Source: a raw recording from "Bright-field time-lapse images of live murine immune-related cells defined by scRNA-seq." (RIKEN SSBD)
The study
The depositors filmed single live mouse cells in bright field, then isolated each with an automated cell picker and used single-cell RNA sequencing to assign its type. One set covers three cell lines (T cell, leukemia, hematopoietic progenitor), apparently imaged as a mixture (inferred from the file name); another covers primary blood CD4+ T, CD8+ T and B cells.

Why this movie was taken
It is one of many single-cell recordings, collected to pair label-free images with a sequencing-based identity; it was not chosen for any event. This cell was assigned to the hematopoietic progenitor line. Nikon Ti2-E, 20x objective, one focal plane, no stain or reporter: grey levels are optical contrast and depend on focus. 30 frames, 1 min apart, 0 to 29 min. The field is 32 x 32 µm (0.08 µm per pixel as shown, enlarged 4x from 0.32 µm per pixel), with fixed contrast and no frames dropped or averaged. The crop appears re-centred on the cell in each frame (inferred), so travel cannot be measured. No treatment or control is recorded; medium, temperature and substrate are unknown.

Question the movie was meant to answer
What do the shape, outline and internal texture of a cell of this type look like over about half an hour, and do they change?

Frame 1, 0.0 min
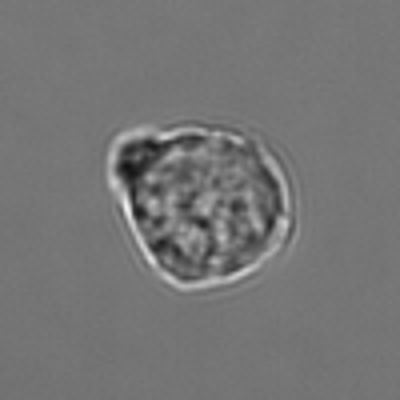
The subject is a single living mouse cell, later assigned by RNA sequencing to a hematopoietic progenitor line. Cells of this kind are typically rounded and loosely attached, with a large nucleus in a fairly thin layer of cytoplasm packed with mitochondria, vesicles and ribosomes. Beneath the membrane, an actin-myosin cortex holds tension against internal pressure. Where the cortex weakens or detaches, pressure can push out a bleb; where actin polymerises against the membrane, the cell extends a ruffle or pseudopod. The recording asks how stable this outline and internal texture are over half an hour without perturbation.

At the start the cell is intact and polarised in shape rather than a resting sphere. Its body is about 13 µm across, bounded by a continuous, sharp edge, and one corner carries a blunt protrusion roughly 3-4 µm wide. The protrusion has its own dark contents, so it is probably a cytoplasm-filled pseudopod or uropod-like bulge rather than a clear, freshly inflated bleb, though a single frame cannot separate these. The flatter flanks and slightly angular far side suggest uneven cortical tension or adhesion. Inside, granular contrast fills the body, consistent with organelles, but without a stain the nuclear border cannot be placed confidently.

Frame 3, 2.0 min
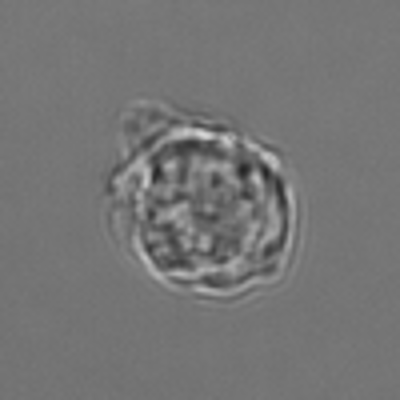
The cell is actively remodelling its surface, pushing out thin, organelle-poor margins around a rounder granular core about 10 µm across. By 1 min a smooth crescent 2-3 µm wide has appeared on the flank opposite the original protrusion, with a clear contour left inside it, and the cell's projected area has grown by about a tenth. By 2 min its lower margin is notched and wavy, and a faint skirt borders the opposite flank.

Expansion within a minute, with an inner boundary remaining, fits a broad bleb in which membrane lifts off the cortex. The later scalloping fits either cortex reassembly and contraction or actin-driven ruffling. One-minute sampling cannot decide. The granular core also loses contrast as the margins spread, so the cell may have flattened, or a focus shift may exaggerate the double contours.

The original protrusion still holds a dark spot at 1 min and becomes a pale, veil-like fold by 2 min. Its edge fades to almost nothing at the same time, so it may have left the focal plane rather than emptied, and its loss of cytoplasm is not shown. The granules rearrange too much between frames to be tracked individually.

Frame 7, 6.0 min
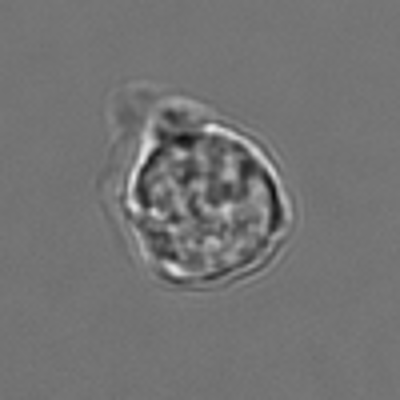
The cell gradually gives up its broad flank expansion and concentrates its protrusive activity at one pole, on the side of the original protrusion. By 3 min the flank crescent is no longer distinct and granular cytoplasm reaches close to that edge. The margin was therefore either pulled back by a reassembled cortex or refilled with cytoplasm; both fit a resolving bleb, and a ruffle folding back is also possible. A faint skirt on the other flank lasts until about 4-5 min, and only at 5 min does the projected area return to its starting value.

At the active pole, the cell gathers a two-lobed fold at 3 min into a compact, dark-filled knob about 3.5-4 µm wide at 4-5 min, lying roughly 25° further around the outline, while the body becomes egg-shaped with a tapered opposite end. By 6 min the knob has become a cap beside a pale veil, and the body is broader and angular. This probably reflects shifting cortical tension, though focus or rotation could contribute, since the veil is blurred.

The protrusive side persists, although its form changes every minute or two. Nothing identifies it as a uropod or leading edge.

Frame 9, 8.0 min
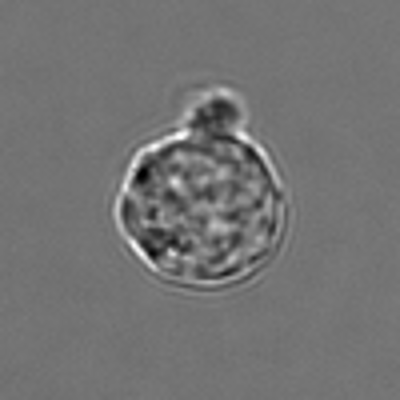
The cell withdraws its spread margins and rounds up, confining its surface activity to one compact knob. By 7 min the pale veil and the skirt along the adjoining flank have shrunk to faint traces. By 8 min the body is nearly round, about 13 µm across, though its flanks keep straight facets. A more evenly tensioned actin-myosin cortex would probably do this, although a loss of adhesion would also let the cell round up.

At the active pole, the cap swells into a dome at 7 min, then stands out at 8 min as a dark, textured knob about 3-4 µm wide on a slightly broader base. These contents argue against a freshly inflated, clear bleb. Cortical contraction may have squeezed cytoplasm into it, or the veil may have folded up and thickened.

The knob resembles the one at 4-5 min, with a paler, spread form between them. That form was also blurred at its edge, so part of the change may be the protrusion tilting out of focus. Between 7 and 8 min the knob moves about 30° around the outline, through cell rotation or drift of the protrusion site.

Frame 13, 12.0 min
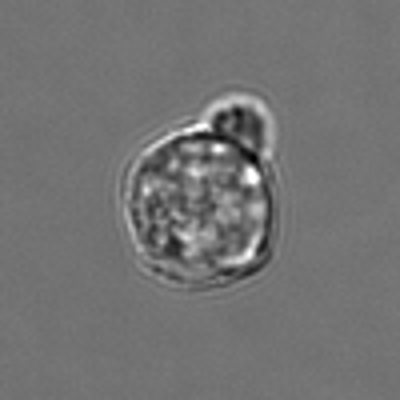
The cell now keeps a long-lived knob at its active pole while tension around the rest of its cortex keeps shifting. The knob stays compact from 8 to 12 min. Persistence and a textured interior favour an organelle-containing protrusion, probably supported by cortical actin, over a single bleb, which in other cells usually retracts within 1-2 min [PMC4632591]. Its texture turns bright and its edge fades at 9 min, and both recover at 10, probably through focus, so texture rather than darkness is the evidence for contents.

The body grows angular and tapers to one side at 10-11 min, then rounds and narrows to about 12 µm by 12 min. The knob now spans about 5 µm including its rim, with a dark border at its base that could be a constriction or overlap with the body. Opposite, a crescent up to 2 µm wide separates the granular core from the margin, resembling the one at 1 min. Cortical contraction driving a new shallow bleb would explain this, but so could rotation or a ruffle.

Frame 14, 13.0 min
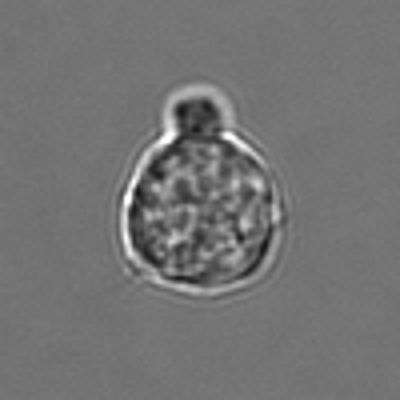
The cell now carries its knob in clear profile, joined to the body by a broad neck, and has lost the crescent on the opposite side. The outline turns smoothly from both shoulders into the knob, and the neck is nearly as wide as the knob's dark-textured interior (about 4 µm). The heavy border at 12 min was therefore more likely overlap with the body than a tight constriction, although a fainter band remains at the base. Nothing here shows the knob pinching off.

The knob has shifted about 30° around the outline in one minute. Rolling of a loosely attached cell would explain both this shift and the clearer base; sliding of the protrusion's cortical anchor is also possible, and the changed granules offer no landmark to decide.

Granular cytoplasm now reaches close to the opposite margin, and the body widens slightly to 12-13 µm. A shallow bleb refilled or retracted within a minute would do this, but rotation or focus could also hide the crescent.

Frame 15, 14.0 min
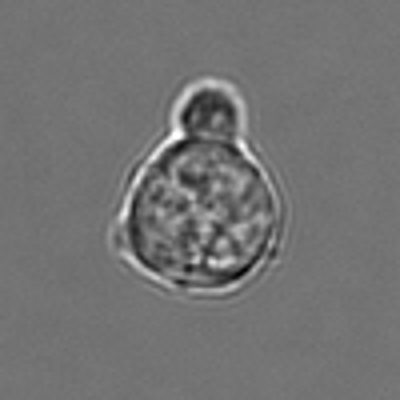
The cell keeps its knob and rounds it out, while the body beside it draws into straighter shoulders. The knob's textured interior widens slightly, from about 4 to 4.5 µm, so it is being held or slightly filled, not withdrawn. A little cytoplasm may have been pressed into it by cortical tension, though a small focus change could account for the difference. The neck has not narrowed, which again gives no support to pinching off. The body's dark contour now runs clearly across the knob's base, with a pale band above it. This could be a cortical boundary beneath the protrusion or simply the curved body overlapping it.

A small, pale bump about 1 µm high now stands on one lower flank, probably a minor bleb or ruffle. It may be the faint fold seen nearby at 13 min: it and a speck on the opposite flank both lie about 25° further around in the same direction, while the knob moves much less. Simple in-plane rolling of the whole cell would not explain that; surface flow or new folds might.

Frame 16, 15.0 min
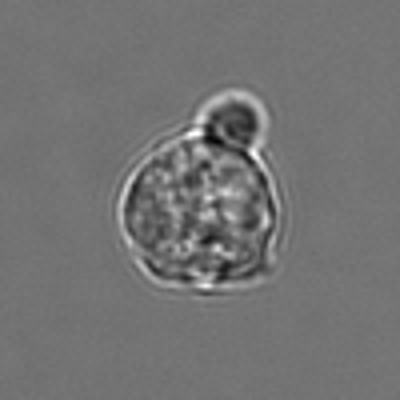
The cell holds its knob but reshapes the opposite pole, so its surface remodelling is no longer confined to the knob. The far margin flattens into a broad, nearly straight side that ends in a pointed corner 1-2 µm across, with a shallow concavity in the flank just above it. Beside the other flank, the edge steps outward from the granular core. Together these suggest a thin skirt or ruffle being pushed out, or a shallow bleb whose margin the cortex is pulling in unevenly.

The small bump from 14 min is gone from its flank, consistent with a brief bleb or fold being withdrawn, though it may have turned out of profile. The corner forms near the earlier speck and could be that fold enlarging.

The knob shifts 15-20° around the outline while its interior stays about 4 µm wide and its neck is no narrower, so it remains stably attached. The heavier dark border on one side of its base suggests tilting and overlap with the body more than constriction; partial rolling is likely but unproven.

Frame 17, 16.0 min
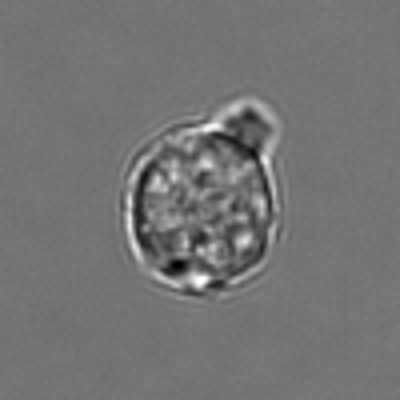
The cell takes back the broad, cornered margin opposite the knob and rounds that pole, so the remodelling seen at 15 min was brief. The pointed corner and the concavity above it are gone, and the body is now a smoother oval, about 11.5 by 13 µm. Cortical contraction pulling in a thin ruffle or shallow bleb would explain this within a minute, though the corner could also have turned out of profile.

A strong dark-and-bright pair, about 1-2 µm per element, now sits at the former flat margin, where a smaller bright spot already lay. It could be a crease left by the folded margin or a refractile granule near the membrane; focus may strengthen it.

The knob remains attached by a broad base but becomes more angular and slightly shorter. The cell may be drawing it in or reshaping its cortex, or it may be tilting, since it also shifts about 10° further around the outline.

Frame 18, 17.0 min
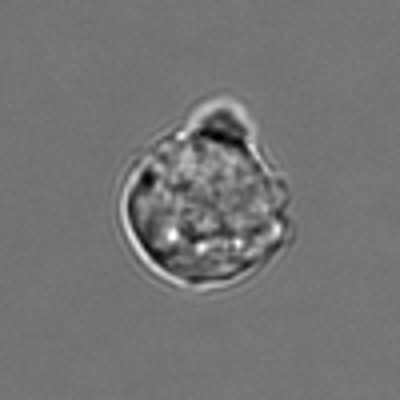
The cell shows a lower, broader knob and starts remodelling the rest of its margin again. The knob's textured interior becomes a dome only about 2 µm tall, its base widens by about 1 µm, and its tip reaches about 0.7 µm less far from the body's centre. The cell could be drawing it partly back. The heavier dark band across its base, however, would equally fit the knob tilting over the body, and one focal plane cannot separate them. There is still no sign of pinching off.

Opposite, a row of bright granules and a dark inner contour now set off a smoother, granule-poor zone about 3 µm deep. It resembles the crescents at 1 and 12 min, so a shallow bleb may have recurred, but the cell has not lengthened along this axis, and internal rearrangement, rotation or focus could also produce it. The zone ends near a new flank notch beside a small lobe, where the cortex may be pulling in unevenly.

The crease-like pair from 16 min is gone. The notch lies about 80-90° around from it, whereas the knob shifted only about 20° in the same direction, so rigid in-plane rolling cannot link them.

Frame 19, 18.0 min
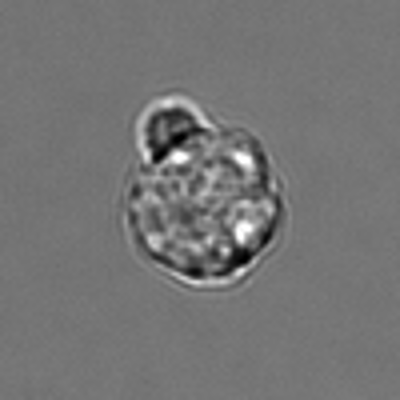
The cell shows its knob as a tall, rounded dome again, but much of that recovery may be a change of view. The textured interior rises from about 2 to 3 µm above a persistent dark band and the base stays broad, near 5 µm, yet the tip reaches no further from the body's centre (about 8 µm). The band itself has moved inward, which fits tilt and overlap better than cytoplasm being pressed out and back. The knob also shifts roughly 35-40° around the outline, so the cell may have rolled partly out of the plane. The neck does not narrow, so the knob is not pinching off.

The small flank lobe and deep notch give way to a broad, smooth shoulder with a shallower indentation. The lobe may have expanded as a low bleb, or been carried round and reshaped. At the opposite pole, the granule-poor zone has gone and granular cytoplasm again nears the edge. A shallow bleb refilling or retracting would explain this, as would rotation. The body is now rounder, about 12 µm across.

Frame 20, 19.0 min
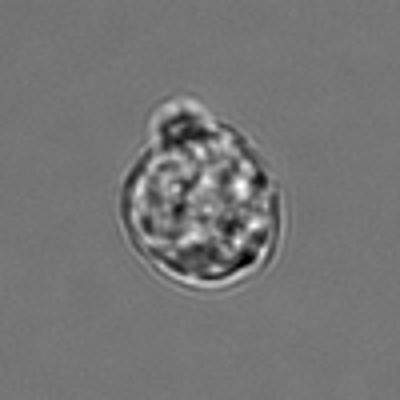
The cell flattens the shoulder beside its knob and lifts a thin margin from the flank just beyond. The broad shoulder at 18 min becomes a nearly straight slope, consistent with local cortical contraction drawing in a low bleb. It ends at a step where the indentation lay, and past that step a smooth outer edge now runs 1-1.5 µm outside the granular core. This could be a shallow bleb displaced from the contracting shoulder, or a ruffle seen edge-on. A double contour on the opposite flank could be a similar thin margin, but focus may produce it.

The knob stays attached by a base of about 4.5-5 µm, while its textured interior becomes lower and less regular. It shifts only about 10° around the outline, so in-plane rolling is slight. Its broader, softer rim suggests tilt or defocus as much as withdrawal, so these swings in height probably overstate real filling and emptying.

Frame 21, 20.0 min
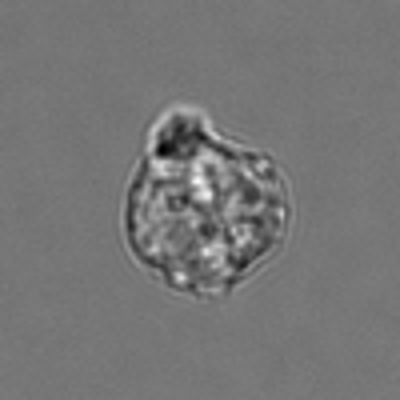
The cell pushes its cytoplasm outward at two sites while pulling in the flank between the knob and one of them. The thin margin lifted at 19 min is now a rounded shoulder about 2 µm deep, with bright granules outside a faint inner contour. This favours a bleb being refilled with cytoplasm over an edge-on ruffle, although overlap of a curved surface could look similar. The straight slope beside the knob has become concave, consistent with continued local cortical contraction, which may help press cytoplasm into the shoulder.

At the opposite pole, the smooth margin breaks into a low lobe about 5 µm wide, bounded by a notch on one side and carrying a small pale bump at its tip. A weakened cortex bulging between tighter flanks would probably do this; ruffling or focus could contribute.

The knob shifts by only about 5° and keeps its broad base, so in-plane rolling cannot explain these changes, though tilt might. It becomes more conical, with its darkest contents near the base, but shows no sign of detaching.

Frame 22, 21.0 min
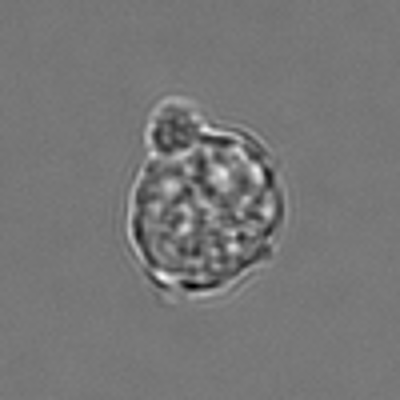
The cell relaxes the flank it had drawn in and rounds its body, while its knob becomes a more distinct sphere. The concave slope beside the knob is now convex and merges with the former shoulder, with a thin outer edge up to about 1 µm beyond the granular core. A weakened cortex there may have let a shallow bleb spread sideways, so the contraction inferred at 20 min was short-lived. A focus change could exaggerate this double contour.

The low lobe opposite is gone, leaving a smooth, heavy edge and a faint wisp, consistent with cortical contraction pulling in a bleb or fold. A small tag about 1 µm across now marks one lower flank, perhaps a residual fold.

The knob stays at nearly the same place on the outline, so in-plane rolling is minimal. Its interior changes from a cone to a ball about 3.5-4 µm across, with shallow indentations and a bright band at its base. This could be mild constriction or the knob tilting into profile; the neck remains about 4 µm wide, so detachment is not shown.

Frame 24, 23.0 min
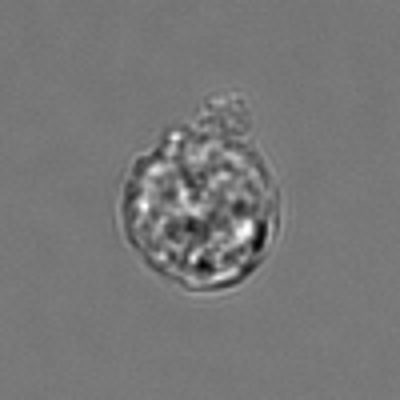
The cell's long-lived knob changes appearance between 22 and 23 min, after a calm minute. At 22 min the knob is still compact, with its contents opening into the body through a neck about 4 µm wide. The bright band at its base has largely gone, weakening the mild constriction I considered at 21 min. The body is smooth and round, and the small tag has disappeared, consistent with withdrawal.

By 23 min a pale, lacy, granular mass about 4-5 µm wide stands roughly 35° around the outline, while a small bright nub marks about where the knob had been. The mass is most likely the same knob turned and tilted to another focal height: it took a similar pale, granular look for one minute at 9 min, shifts of this size also occurred at 12-13 and 17-18 min, and the body's bright rim fades too. Unfolding into a ruffle-like veil, or collapse beside a newly formed knob, remain possible. The mass still adjoins the body, so shedding is not shown.

The flank beside the nub becomes uneven, while a strong dark-bright pair appears across the cell, perhaps a membrane fold or refractile granule.

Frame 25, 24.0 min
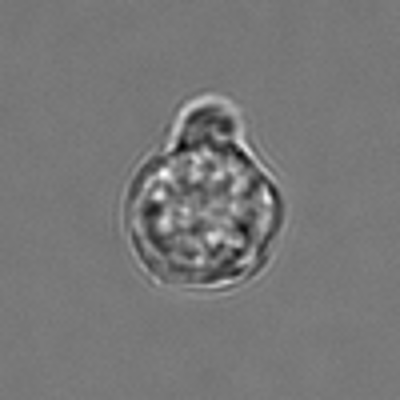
The cell has its compact knob back after one minute, so the lacy mass at 23 min was not a lasting collapse, and no separate fragment remains in view. The knob again has a dark-textured interior about 4 µm wide and joins the body through a base of about 5 µm, which argues against shedding. It lies only about 10° from the former mass but nearly 25° from the nub, so the mass was probably the knob itself. A veil could have folded up and been refilled with cytoplasm, but the knob's bright rim and the body's edge sharpen together, which favours the knob having tilted or left focus for a minute.

The body remains about 12 µm across, but a smooth margin 1-1.5 µm wide now separates the granular core from the edge along much of the side away from the knob. This resembles earlier shallow blebs, although focus may exaggerate it. One flank draws straight from the knob to a rounded shoulder, probably through uneven cortical tension, and the strong dark-bright pair has gone.

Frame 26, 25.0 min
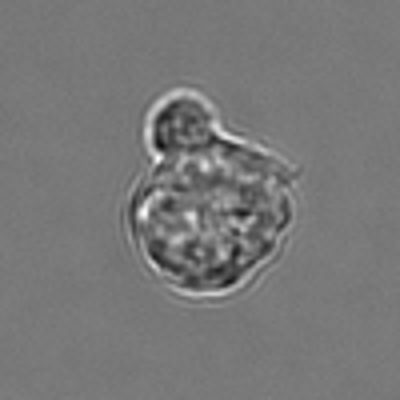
The cell stretches a thin margin along the flank beside its knob while taking back the smooth border around the rest of its body. The straight slope at 24 min now runs about 7 µm from the knob and ends in a pointed, faint corner overhanging the body by about 1 µm. This thin, angular form favours an actin-supported ruffle or a membrane fold under tension over a rounded, pressure-driven bleb, although one frame cannot prove it. Away from the knob, granular cytoplasm again nears the edge, as if shallow blebs had refilled or retracted; a focus change could also remove the double contour.

The knob becomes a clearer ball about 4.5 µm across, with a sharp cleft on the side opposite the sheet. Its neck remains about as wide as its interior, so it is not pinching off. It shifts nearly 20° around the outline while the sheet's corner stays near the former shoulder. Rigid in-plane rolling alone cannot explain that, but local cortical remodelling or tilt might.

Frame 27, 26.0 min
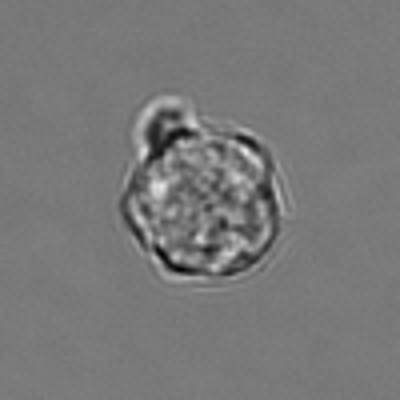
The cell takes back most of the thin, pointed sheet beside its knob and rounds its body to about 12 µm across. Losing this margin within a minute fits contraction of a ruffle or slackening of a stretched fold, though the sheet may have turned out of profile. A remnant may survive: further along the same flank a faint flap about 4 µm long still stands about 1.5 µm off the edge, or is a new fold. The margin is otherwise gently scalloped: a low lobe curves out on that flank, and on the opposite flank a blunt corner leads into a straight facet ending at a small notch. These arcs probably mark uneven cortical tension, perhaps with very shallow blebs. Much of the body's edge has switched from a bright to a dark rim, so the bright lines just inside it may be a focus effect.

The knob now shows less of its textured interior, about 3.5 µm wide, above a heavy dark band continuous with the body's contour. Its base still spans 4.5-5 µm and its rim is softer, favouring tilt and overlap with the body over constriction; partial withdrawal remains possible. It moves only about 10° around the outline, so in-plane rolling alone cannot explain the lost sheet.

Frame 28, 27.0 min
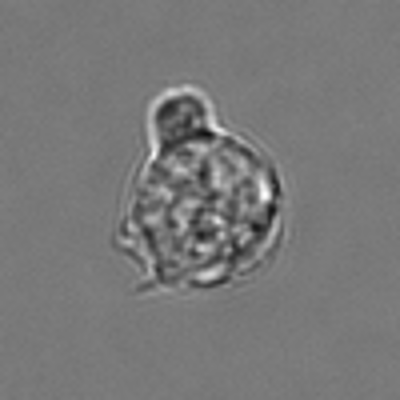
The cell throws out thin, organelle-poor folds at the pole away from its knob, ending the rounding seen at 26 min. Where a straight facet ran to a small notch, a pale, creased flap now reaches about 2 µm beyond the granular core, and a tapered spike about 2 µm long projects just past it. Such pointed, thin forms fit an actin-supported ruffle or membrane pulled into folds better than a rounded, pressure-driven bleb. Further round, a smooth crescent about 1 µm wide and a bright, lens-shaped pocket lie outside the core's inner contour. These could be shallow blebs or the same skirt seen at another angle, with focus exaggerating the double edge.

The knob again shows a textured interior about 4 µm wide on a base of about 5 µm, with a sharp rim. This rapid return makes the partial withdrawal I left open at 26 min less likely than tilt. It shifts only about 10° around the outline, so in-plane rolling alone does not explain the new folds.

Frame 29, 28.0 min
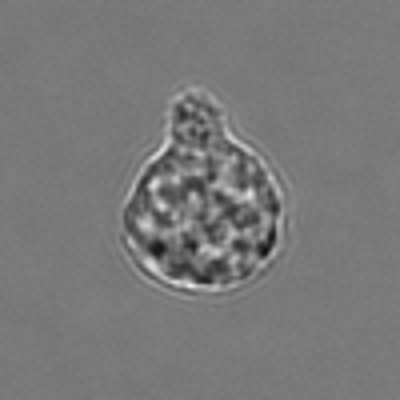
The cell takes back the thin folds opposite its knob and smooths that pole, so the protrusive burst at 27 min lasted no more than about two minutes. The creased flap, the spike and the bright pocket are all gone, leaving an even, rounded margin with only a narrow bright crescent along part of it. Actin disassembly with cortical contraction could withdraw a ruffle this fast, though the folds may also have turned or dropped out of the focal plane.

On the knob side, both shoulders now slope almost straight into a neck about 4.5 µm wide, giving the cell a flask shape that suggests tension along those flanks. The dark band at the knob's base has disappeared, and granular texture runs without a break from body to knob. The band was therefore more likely overlap or focus than a lasting cortical partition, and cytoplasm is probably continuous through the neck. The knob's softer rim and finer texture suggest a slight tilt or focus change; it shifts only about 10° around the outline.

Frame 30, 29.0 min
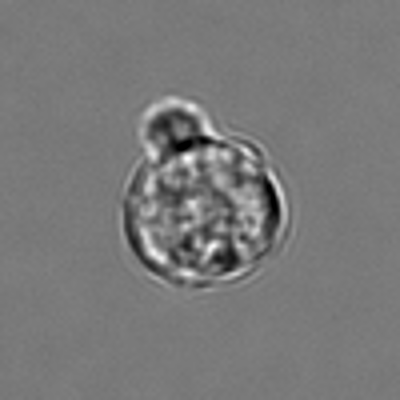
The cell gives up its flask shape and rounds its body to about 12-13 µm, probably as tension along the two shoulders evens out. The straight flanks now bulge outward, so the knob meets the body at sharper angles. A low lobe about 3 µm wide, ending in a small notch, rises from one shoulder; a shallow bleb or ruffle would explain it.

The knob's textured interior stays about 4 µm wide but shows only about 3 µm of height above a heavy dark band. That band was absent a minute ago, and the body's rim has darkened with it, favouring tilt or focus over a new cortical partition. The base still spans about 5 µm, so detachment is not shown. The knob shifts about 15° around the outline.

Over the half hour, the cell kept a granular body and a recurrent, probably single knob while its thin margins came and went within minutes. Neither the knob's function nor the forces behind it can be settled without labels.

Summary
The cell combines a lasting protrusion with a fast-changing surface. In cells of this kind, an actin-myosin cortex holds tension against internal pressure. Local weakening can release blebs, and actin assembly can push out ruffles. Either could produce the thin margins seen here, with shifting focus as a further cause.

A blunt, dark-filled protrusion is present at 0 min, looks like a pale veil by 2 min and a knob at 4-5 min. It is spread and blurred again at 6 min and compact from 8 min. It then persists to 29 min on a base of about 4-5.5 µm. At 9 and 23 min, and more mildly at 28 min, it turns pale and granular for one frame, probably by tilting to another focal height. When its tip looks shorter, the dark band at its base is usually heavier, so its changes in height are probably largely tilt over the body. It never visibly pinches off.

Elsewhere, smooth crescents, lobes and pointed folds come and go within a minute or two, notably at 1-2, 12, 15, 20, 25 and 27 min. Between bursts the body rounds to about 12-13 µm, as at 13, 22 and 29 min. It neither divides nor visibly disintegrates.

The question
The movie answers the question partly. This cell has a rounded to angular, granular body about 12-13 µm across, usually with one textured knob, as at 13, 18, 24 and 29 min. Its overall plan is stable, but its outline is not: thin margins appear and vanish between consecutive frames, as at 14-16 and 26-28 min. Its interior stays granular, but the pattern is remade almost completely each minute: even after allowing for in-plane rotation, frames 1 min apart match hardly better than frames 9 min apart. Rigid rolling in the plane therefore cannot explain it; real rearrangement, turning out of the plane and focus change remain. The nucleus is never resolved, and one-minute sampling blurs margin width. Three other cells of this line show that the shape is not universal: one carries a knob through most of its recording, one gains a large granular lobe part-way, and one stays round without a lasting knob and keeps much more of its texture between frames. One leukemia cell was elongated with a blunt pole, and one T cell stayed rounded, which is too few to say what distinguishes the types.

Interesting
1. The knob outlasts every other protrusion, and a similar one in another cell of the line suggests it is not an accident of this cell. It could be a uropod-like pole; in polarised human CD34+ progenitors, moesin, CD43 and CD44 occupy the uropod while actin marks the leading edge [PMC2794375]. It could also be a stable bulge or, less likely, an attached fragment, since texture runs through the neck at 28 min. Confidence is high for persistence, low for identity. Test by live ERM or CD44 labelling, and cytoplasmic photobleaching across the neck.

2. The knob swings rather than circling. From 7 min it stays within a sector of about 60°, with jumps of about 25-40° within a minute at 7-8, 12-13, 17-18 and 22-23 min, whereas at 0-3 min it lay at or beyond one edge of that sector. This could reflect rocking about an attachment, or persistent polarity. Confidence is high for the confinement, assuming the crop is not rotated, and low for the cause. Test with uncropped tracks, surface beads and z-stacks.

3. Folds often appear opposite the knob (1, 12, 15 and 27 min) but also beside it (19 and 25 min). This could be front-rear polarity or general cortical instability. Confidence is low. Test with actin and membrane reporters at 1-2 s intervals, myosin or Arp2/3 inhibition, and a viability dye to exclude stress.

